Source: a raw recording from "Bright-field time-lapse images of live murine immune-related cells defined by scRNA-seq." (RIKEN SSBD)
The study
The depositors filmed single live mouse cells in bright field, then isolated each with an automated cell picker and assigned its type by single-cell RNA sequencing. One set covers three cell lines (T cell, leukemia, hematopoietic progenitor); the other covers primary peripheral blood mononuclear cells (CD4+ T, CD8+ T and B cells).

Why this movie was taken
It is one of many recordings in a collection pairing live-cell images with sequencing-defined types, and was not chosen for any event. It shows a primary cell typed as CD8+ T. Imaging is greyscale transmitted light, one focal plane, 20x objective (Nikon Ti2-E); brightness is optical contrast and depends on focus, and there is no fluorescent marker. There are 30 frames, 1 min apart, 0 to 29 min. The field is a 32 x 32 µm crop, enlarged 4x from 100 x 100 pixels (0.08 µm per pixel as shown), so fine detail is limited. The crop appears to be re-centred on the cell in each frame (inferred), so travel across the dish cannot be read. Any other cell in view is of unknown type. No treatment, stimulus or control is recorded; medium, temperature and substrate are unknown.

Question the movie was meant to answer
What do the outline, size and internal texture of this cell look like in bright field, and do they change over 29 min?

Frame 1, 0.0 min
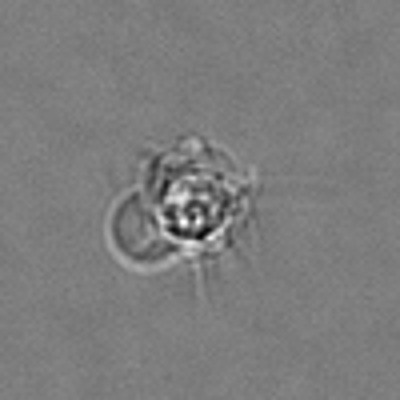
A CD8+ T cell from mouse blood is a small lymphocyte, mostly nucleus with a thin rim of cytoplasm. An actin cortex under its membrane, tensioned by myosin II, opposes internal pressure. Where the membrane detaches from the cortex, or the cortex ruptures, fluid pushes out a bleb. In a healthy cell, actin reassembles beneath the bleb and myosin pulls it back, often within a minute or two (PMC4632591); in cytotoxic T cells made to bleb by depleting Arp3, retraction took about half a minute (PMC7028084). In a dying cell, blebs can persist or swell. With no recorded stimulus, this movie probes only whether the cell holds its shape and internal texture over 29 min.

This cell is already far from a resting, smooth sphere. Its compact body, about 6 µm across, is coarsely textured, consistent with a dense nucleus and crowded organelles, though defocus could exaggerate the mottling. A smooth, nearly clear lobe about 6.5 µm across balloons from one side, as expected of a bleb filled with dilute cytosol and few organelles. Smaller bulges crowd the shoulder next to it, a rounded knob about 1.3 µm across sits at the pole facing away from a thin, straight process about 3 µm long, and fainter straight streaks leave the cell on other sides. These are probably filopodia or retraction fibres.

The lobe's size suggests a weakened cortex and perhaps injury or early death, but a motile blebbing cell, or a neighbouring cell or ghost pressed against it, remains possible. Whether the lobe retracts should help separate these.

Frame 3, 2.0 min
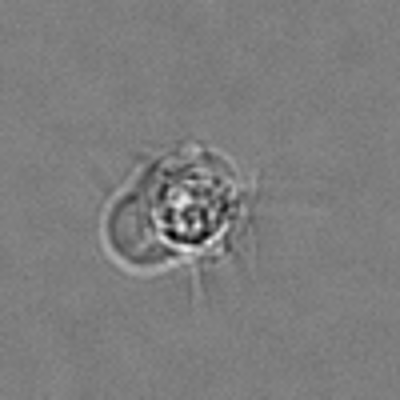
The cell is not pulling its large lobe back. Instead, the lobe broadens toward the shoulder and its base widens where it joins the body. The cleft between them is still sharp at 1 min, but by 2 min it has gone, and one smooth, taut outline runs from the lobe onto the cell's shoulder. In that minute the shoulder-side half of the lobe moves out by roughly 0.3–0.4 µm while its free end, near the process, stays put. Probably the membrane peeled off the cortex sideways along the shoulder, or a neighbouring small bleb merged with the lobe, and cytosol filled the gap. A spreading, actin-driven protrusion could also smooth the edge, and without an actin marker the two can't be separated.

This shared outline makes a separate neighbour or ghost less likely. The lobe's interior stays nearly clear, so organelles still appear to be held back in the mottled body. Two minutes without retraction is long for a healthy bleb, which mildly favours weak cortical repair, but it doesn't establish death. The thin process persists, so that attachment or protrusion is stable on this timescale.

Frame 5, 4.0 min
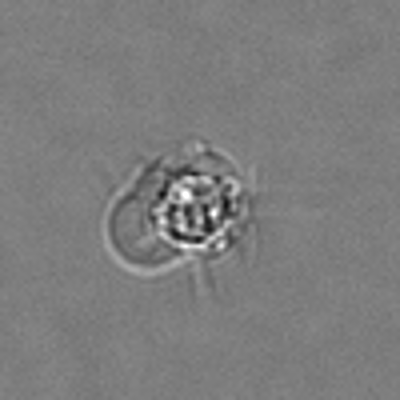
The cell rearranges its dense interior and clears the space beneath part of its membrane. Opposite the thin process, the crescent between mottled body and outer membrane loses its faint internal streaks and looks clearer, while the body's strong edge and the membrane hardly move. At that pole the small rounded knob shrinks from about 1.3 to 0.9 µm, as a small bleb might if it were retracting or flattening into the membrane. Next to the process, a second thin, rounded membrane outline becomes visible beyond a small bright granule or vesicle. Small pockets of fluid or cytoplasm are probably being redistributed under loosened membrane. The body's bright and dark spots also regroup and sharpen, the largest change in its texture so far. A focus shift could contribute to all of this, so I wouldn't call it nuclear condensation.

The large lobe stays nearly clear and about the same size, now without retraction for at least 4 min. That further weakens the case for a rapidly cycling bleb and is compatible with failing cortical repair. If the knob really was retracted, though, some cortical activity survives elsewhere. The continuous outer outline gives no sign of overt lysis, and a stable protrusion in a living cell remains possible.

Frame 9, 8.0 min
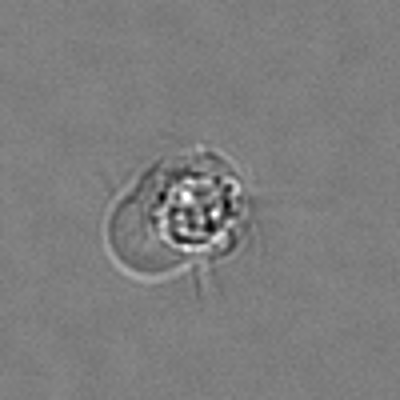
The cell is slowly enlarging its clear lobe rather than retracting it. The lobe's free end, on the side toward the thin process, moves out by about 0.5 µm, mostly after 5 min, while its far flank and the membrane opposite the process hardly shift, so re-centring alone doesn't explain it. A slow creep like this fits a little fluid entering under a poorly restrained membrane, though slow spreading is also possible.

The dense body keeps its main bright spots in nearly the same arrangement for 4 min, so its contents seem to be held together, perhaps by a stiff cytoskeletal mesh around the nucleus. The exception is beside the process: the small granule or vesicle blends into the body's edge by 6 min, and by 7–8 min a sharper dark rim curves around it. Local vesicle or cytoplasm movement is likely, but overlap or a focus shift could mimic fusion. The outer outline remains continuous, with no sign of lysis.

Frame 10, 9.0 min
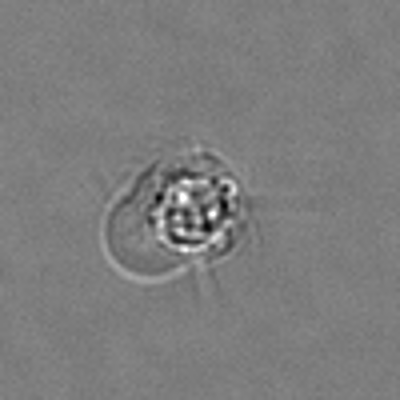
The cell holds its swollen shape through this minute. The lobe's outer edge and the bright spots of the dense body move the same way by about 0.2–0.3 µm, so this is a whole-cell shift or re-centring and not further lobe growth. The slow enlargement has paused or is too small to resolve. Nine minutes without retraction still favours weak cortical repair, while the preserved spot pattern suggests the organelles remain mechanically held together.

The thin process changes most: its crisp dark line gives way to a broader, paler streak. It may be tilting or slackening out of the focal plane, which a thin membrane fibre can do as tension or attachment changes. A fainter straight streak on another side of the cell also turns paler, so a small focus shift could explain both, and I wouldn't call this detachment. Beside the process, the bright patch narrows and a small dark spot appears next to it, consistent with local vesicle or cytoplasm rearrangement, though the same focus caveat applies.

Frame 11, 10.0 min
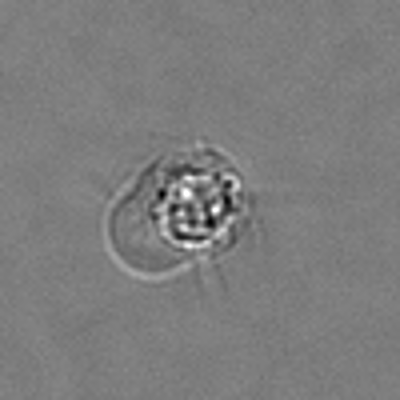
The cell is holding its swollen shape for another minute, with no sign that the cortex is recapturing the lobe. The lobe rim and the body's bright spots again shift together, by about 0.3–0.4 µm, so this is whole-cell movement or re-centring, not growth or retraction. The spots keep their arrangement, which suggests that the nucleus and organelles are still mechanically coupled, even though active movement inside appears slight.

The thin process spreads further into two faint, diverging edges, and the delicate membrane outline beside it also fades. The dense body and the lobe rim stay fairly crisp, so these fine structures probably sit at a different height and have tilted or drifted out of focus. A line splitting into paired edges is typical of a defocused fibre, so this does not show branching or detachment. After 10 min without recoil, a stalled bleb with weak cortical repair remains the better guess, but a stable protrusion is still possible.

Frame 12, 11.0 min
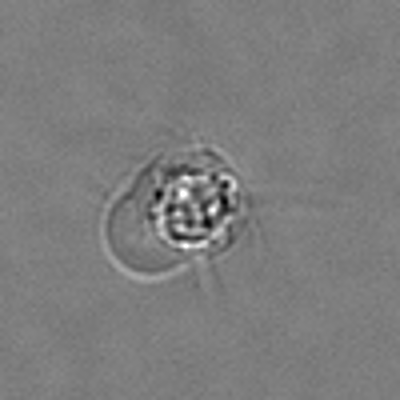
The cell still isn't recovering its lobe: the rim and the body's main spots move together by about 0.2 µm, so this shift is again whole-cell movement or re-centring. The preserved spot pattern means the nucleus and organelles remain coupled, while the lobe stays nearly clear.

The membrane may be adjusting locally. On the side away from the lobe, its outline becomes smoother and straighter and sits slightly farther from the body, perhaps because a little cytosol shifted beneath loosened membrane. A tiny bright tip on the outline near there blends into the rim, as a small protrusion might if it flattened or tilted. Where the lobe meets the shoulder, the inner edge shows a clearer kink, possibly a remaining cortical attachment holding the membrane in. These changes are near the resolution limit, and focus could produce them.

The process remains a broad, pale streak, so its attachment can't be judged. The outline shows no obvious break, and stalled cortical repair remains a guess.

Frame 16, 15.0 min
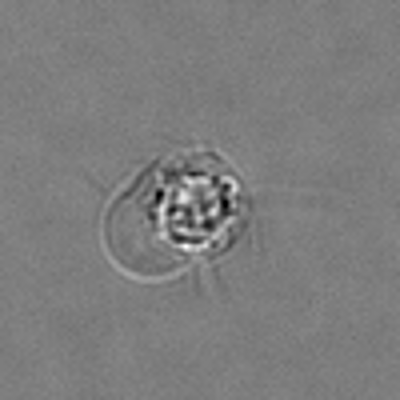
The cell's lobe starts to creep outward again, but now on the flank next to the shoulder. Its free end holds still over these four minutes, while from about 13 min the shoulder-side flank moves out by roughly 0.2–0.3 µm relative to the dense body. Pressure and membrane tension are therefore not quite balanced, and the membrane is probably yielding slowly where its grip on the cortex is weakest, with no visible cortical recapture. The lobe's rim also fades gradually while the body's contrast hardly drops. The lobe's contents may be growing more dilute and so closer to the medium in refractive index, but slow focus drift could do the same.

The dense body keeps its main spots in place, with no obvious scattering or jiggling of granules, so its contents still behave like a cohesive gel. The brightest spots soften gradually, and faint texture appears in the crescent opposite the process by 14–15 min. A few vesicles or some cytoplasm may be entering that space, but a small focus change could explain both. Along the shoulder, the inner line runs more distinctly parallel to the outer membrane, perhaps remnant cortex or a membrane fold.

The faint straight streaks on several sides of the cell have been there since the start and persist, as retraction fibres from earlier spreading might. The original process also persists as diverging edges, which supports defocus and not detachment.

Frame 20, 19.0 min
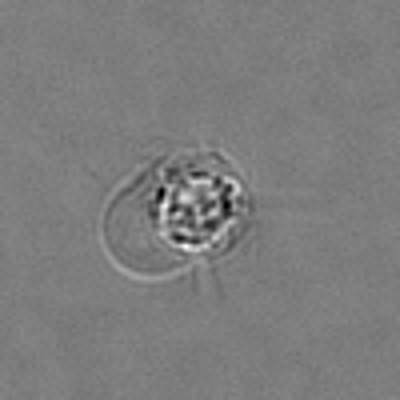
The cell keeps letting its lobe creep toward the shoulder and still shows no cortical recapture. Over these four minutes the shoulder-side flank moves out by about another 0.2 µm while the free end stays put, and the lobe's rounded edge now fits a circle about 8.3 µm across. The rate, near 0.05 µm per minute, is far slower than the expansion of an ordinary bleb, so fluid is probably seeping in, or the membrane is yielding slowly, under little restraint. The lobe now outlasts a typical healthy bleb many times over, so weak cortical repair remains likely. But an intact outline and clear lobe give no sign of lysis, and this slow change doesn't establish whether the cell is alive.

The dense body keeps its main spots in place, so its contents still seem mechanically coupled. Only its edge changes slightly: the dark band nearest the process gradually separates into two patches, and a small dark spot persists in the crescent opposite it from about 16 min. This modestly supports some material in that space, perhaps a vesicle.

Along the shoulder, the inner kink softens and a faint arc becomes clearer outside the main outline. A membrane fold may be relaxing or tilting as the lobe widens there, but the process's paired edges also spread further, so continued focus drift could contribute.

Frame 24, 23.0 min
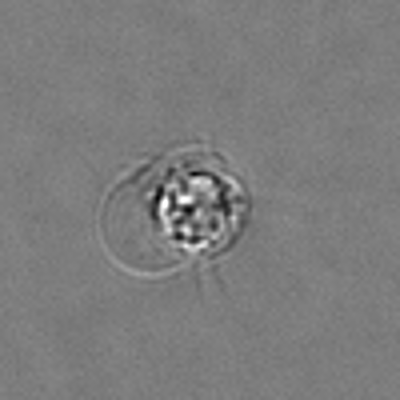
The cell's lobe goes on creeping toward the shoulder until 22 min, by about 0.2 µm on that flank, while the body's main spots stay put. Between 22 and 23 min its appearance changes abruptly: the body's texture regroups into fewer, stronger patches, a continuous dark arc forms along its edge, and the shoulder membrane becomes a smooth arch with a clearer notch where it meets the lobe.

In that same minute the lobe's free end moves about 0.3 µm closer to the body and its shoulder-side flank moves about 0.2 µm outward, so the lobe swings toward the shoulder and does not shrink. Defocus alone would not be expected to push the two flanks the same way, which favours a small roll or tilt of the cell, exposing a different optical section of nucleus and organelles. A focus step probably contributes, since the process's edges change too. I wouldn't call the new texture chromatin condensation, or the inward move of the free end cortical recapture.

The lobe rim keeps paling, as it has done gradually, and is not a sign of this step alone. Dilution of the lobe's contents or focus drift could explain the slow fade. The lobe remains nearly clear and the outline shows no obvious break, so there is still no sign of lysis. If the new pattern persists, a lasting roll becomes more likely.

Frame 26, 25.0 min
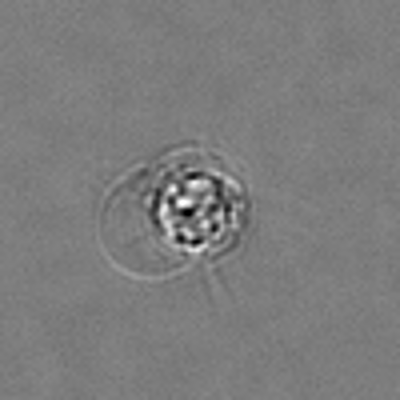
The cell keeps its lobe inflated, but the contour where the lobe meets the shoulder changes. At 23 min one line still bridges the two. By 24 min, and again at 25 min, they are separate arcs with a paler gap and deeper notch between them. A residual cortical attachment may be holding the membrane in there, partly reversing the smoothing seen by 2 min, or that stretch may have tilted out of focus. A tear is unlikely, since the lobe doesn't collapse. Its free end and the body's central spots move together by about 0.25 µm, so that end isn't growing; on the shoulder side the lobe still sits about 0.1–0.2 µm farther out.

The central bright and dark spots that appeared at 23 min persist and strengthen, while the bright streak facing the lobe fades and the dark arc breaks into patches. The old pattern does not come back, which fits a lasting roll or tilt of the body, or a lasting change of focus, better than a passing flicker.

The process's paired edges swing roughly 0.5 µm away from the lobe while the body barely moves sideways. The fibre may be pivoting at its base as the cell rolls, though focus could contribute.

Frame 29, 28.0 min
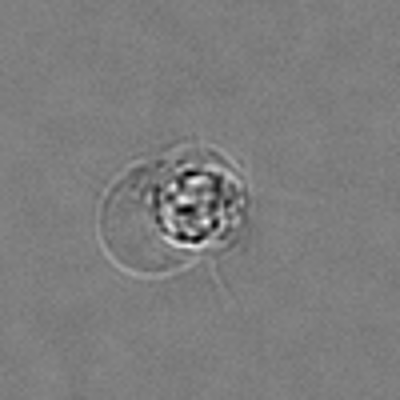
The cell is still not recovering its lobe. From 25 to 28 min the lobe's edge and the body's spots shift together by no more than about 0.2 µm, so pressure and membrane tension probably remain balanced. The outline shows no collapse or obvious break.

The thin process has stayed with the cell. Between 27 and 28 min its paired edges become one crisp line again, lying between them and reaching the cell margin, which supports defocus over branching or detachment. The line now bends near its base, so the fibre may carry less tension than at the start.

The lobe rim sharpens in the same minute, pointing to a focus step. The body's central spots largely survive it, giving modest support to a real slight roll or settling after 22 min, though its edge pattern changes again. Faint spots at the lobe's base near the shoulder could be vesicles or cytoplasm entering, but one refocused frame cannot establish that.

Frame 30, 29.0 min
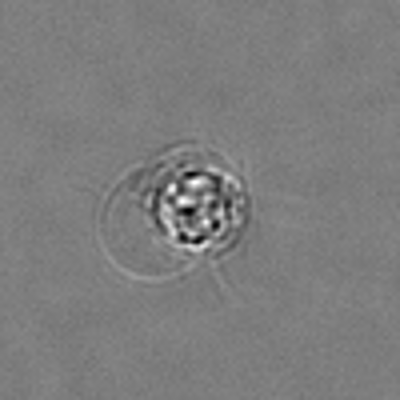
The cell ends the recording still swollen, with its cortex having recaptured none of the lobe. The lobe's free end lies only 0.1–0.2 µm farther out while its shoulder-side flank seems to move slightly inward, and the rim pales and doubles and the process blurs again, so this is better explained by a focus step than by renewed growth.

The body's central spots keep their positions, so the nucleus and organelles still appear mechanically coupled. Two small dark spots between shoulder and lobe also survive the focus change, modestly supporting vesicles or cytoplasm there. The fainter marks inside the lobe blur into a smudge and remain uncertain.

Over 29 min, the lobe was never pulled back: it grew first at the shoulder, then at its free end, and from about 13 min crept toward the shoulder again, reaching roughly 8.5–9 µm across from 6.5 µm, while its rim faded. The body's texture stayed almost frozen from minute to minute except for the regrouping at 2–4 min and the step at 22–24 min. A poorly restrained, slowly swelling bleb with weak cortical repair fits best, though a stable protrusion remains possible. Later typing by sequencing implies that usable RNA remained, which argues against complete lysis but doesn't establish viability.

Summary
A lymphocyte keeps its shape by balancing internal pressure against an actomyosin cortex attached to its membrane. Healthy blebs usually form where that attachment fails and retract once the cortex is rebuilt, often within a minute or two (PMC4632591).

This CD8+ T cell begins with a dense, mottled body about 6 µm across, a clear lobe of similar size, smaller bulges and a thin process. By 2 min the cleft between lobe and shoulder has smoothed, probably through further membrane detachment or merging of blebs, and by 4 min a small knob at the pole opposite the process has shrunk. The lobe's free end creeps outward by about 0.5 µm, mostly at 5–8 min. From about 13 min the shoulder-side flank creeps instead, by roughly 0.5 µm or more by 22 min, while the lobe's rim slowly fades. At 22–24 min the lobe swings toward the shoulder, a notch deepens and the body's texture switches, fitting a small roll with some change of focus.

The body stays compact and never visibly enters the lobe, apart from possible small spots late on. A poorly restrained, slowly swelling bleb with weak cortical repair fits best, but a stable living protrusion remains possible.

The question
The movie answers this partly. Outline is the clearest answer: the cell is asymmetric, and its lobed, cleft margin at 0 min becomes a smoother, inflated contour by 2–8 min (compare 0 and 8 min), with a new notch from 24 min. The dense body stays near 6 µm. The clear lobe grows slowly through most of the movie: its rounded edge fits a circle of about 6.5 µm at 0 min, 7.7 µm at 8 min, 8.3 µm at 19 min and 8.5–9 µm at the end. Volume cannot be read from one plane.

Internal texture is coarse in the body and nearly absent in the lobe throughout. The body's spots regroup at 2–4 min, hold from 4 to 22 min with gradual softening, then switch at 22–24 min to a pattern largely kept to 29 min, which could reflect a roll or focus. Viability and chromatin state are not resolved.

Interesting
1. The lobe persists for 29 min, keeps enlarging slowly, largely excludes granules, and loses about half of its rim contrast while the body loses little. This could mean failed cortical repair, injury or early death with diluting cytosol; loss of ATP weakens membrane–cytoskeleton attachment and lets pressure drive blebs (PMC3513597). I am confident of persistence and fairly confident of growth, but not of cause, and focus drift could explain the fading. Imaging F-actin and myosin with annexin V and a membrane-impermeant DNA dye would separate these from an actin-supported protrusion. Mitochondrial-transcript fraction in the matched sequencing could be compared across similar cells.

2. The process is straight at 0 min but bent and angled away from the lobe at 29 min. A tether may have slackened or pivoted as the cell rolled. I am moderately sure of the changed angle, less of the cause; a membrane dye with z-stacks and adhesion imaging would test it.

3. The body's texture barely changes from one minute to the next (median correlation 0.96), while five other T cells compared from the same collection, three CD8+ and two CD4+, re-texture much more (0.26–0.80) and several also crawl or change shape. A stiff cytoskeletal mesh, a reduced energy supply or death could hold the spots still. I am fairly sure that this interior is unusually still, less of why, because 1-min sampling misses fast jiggling and a firmly attached cell would also turn less. Fast organelle tracking with a mitochondrial-potential dye, before and after actin disruption, would help.

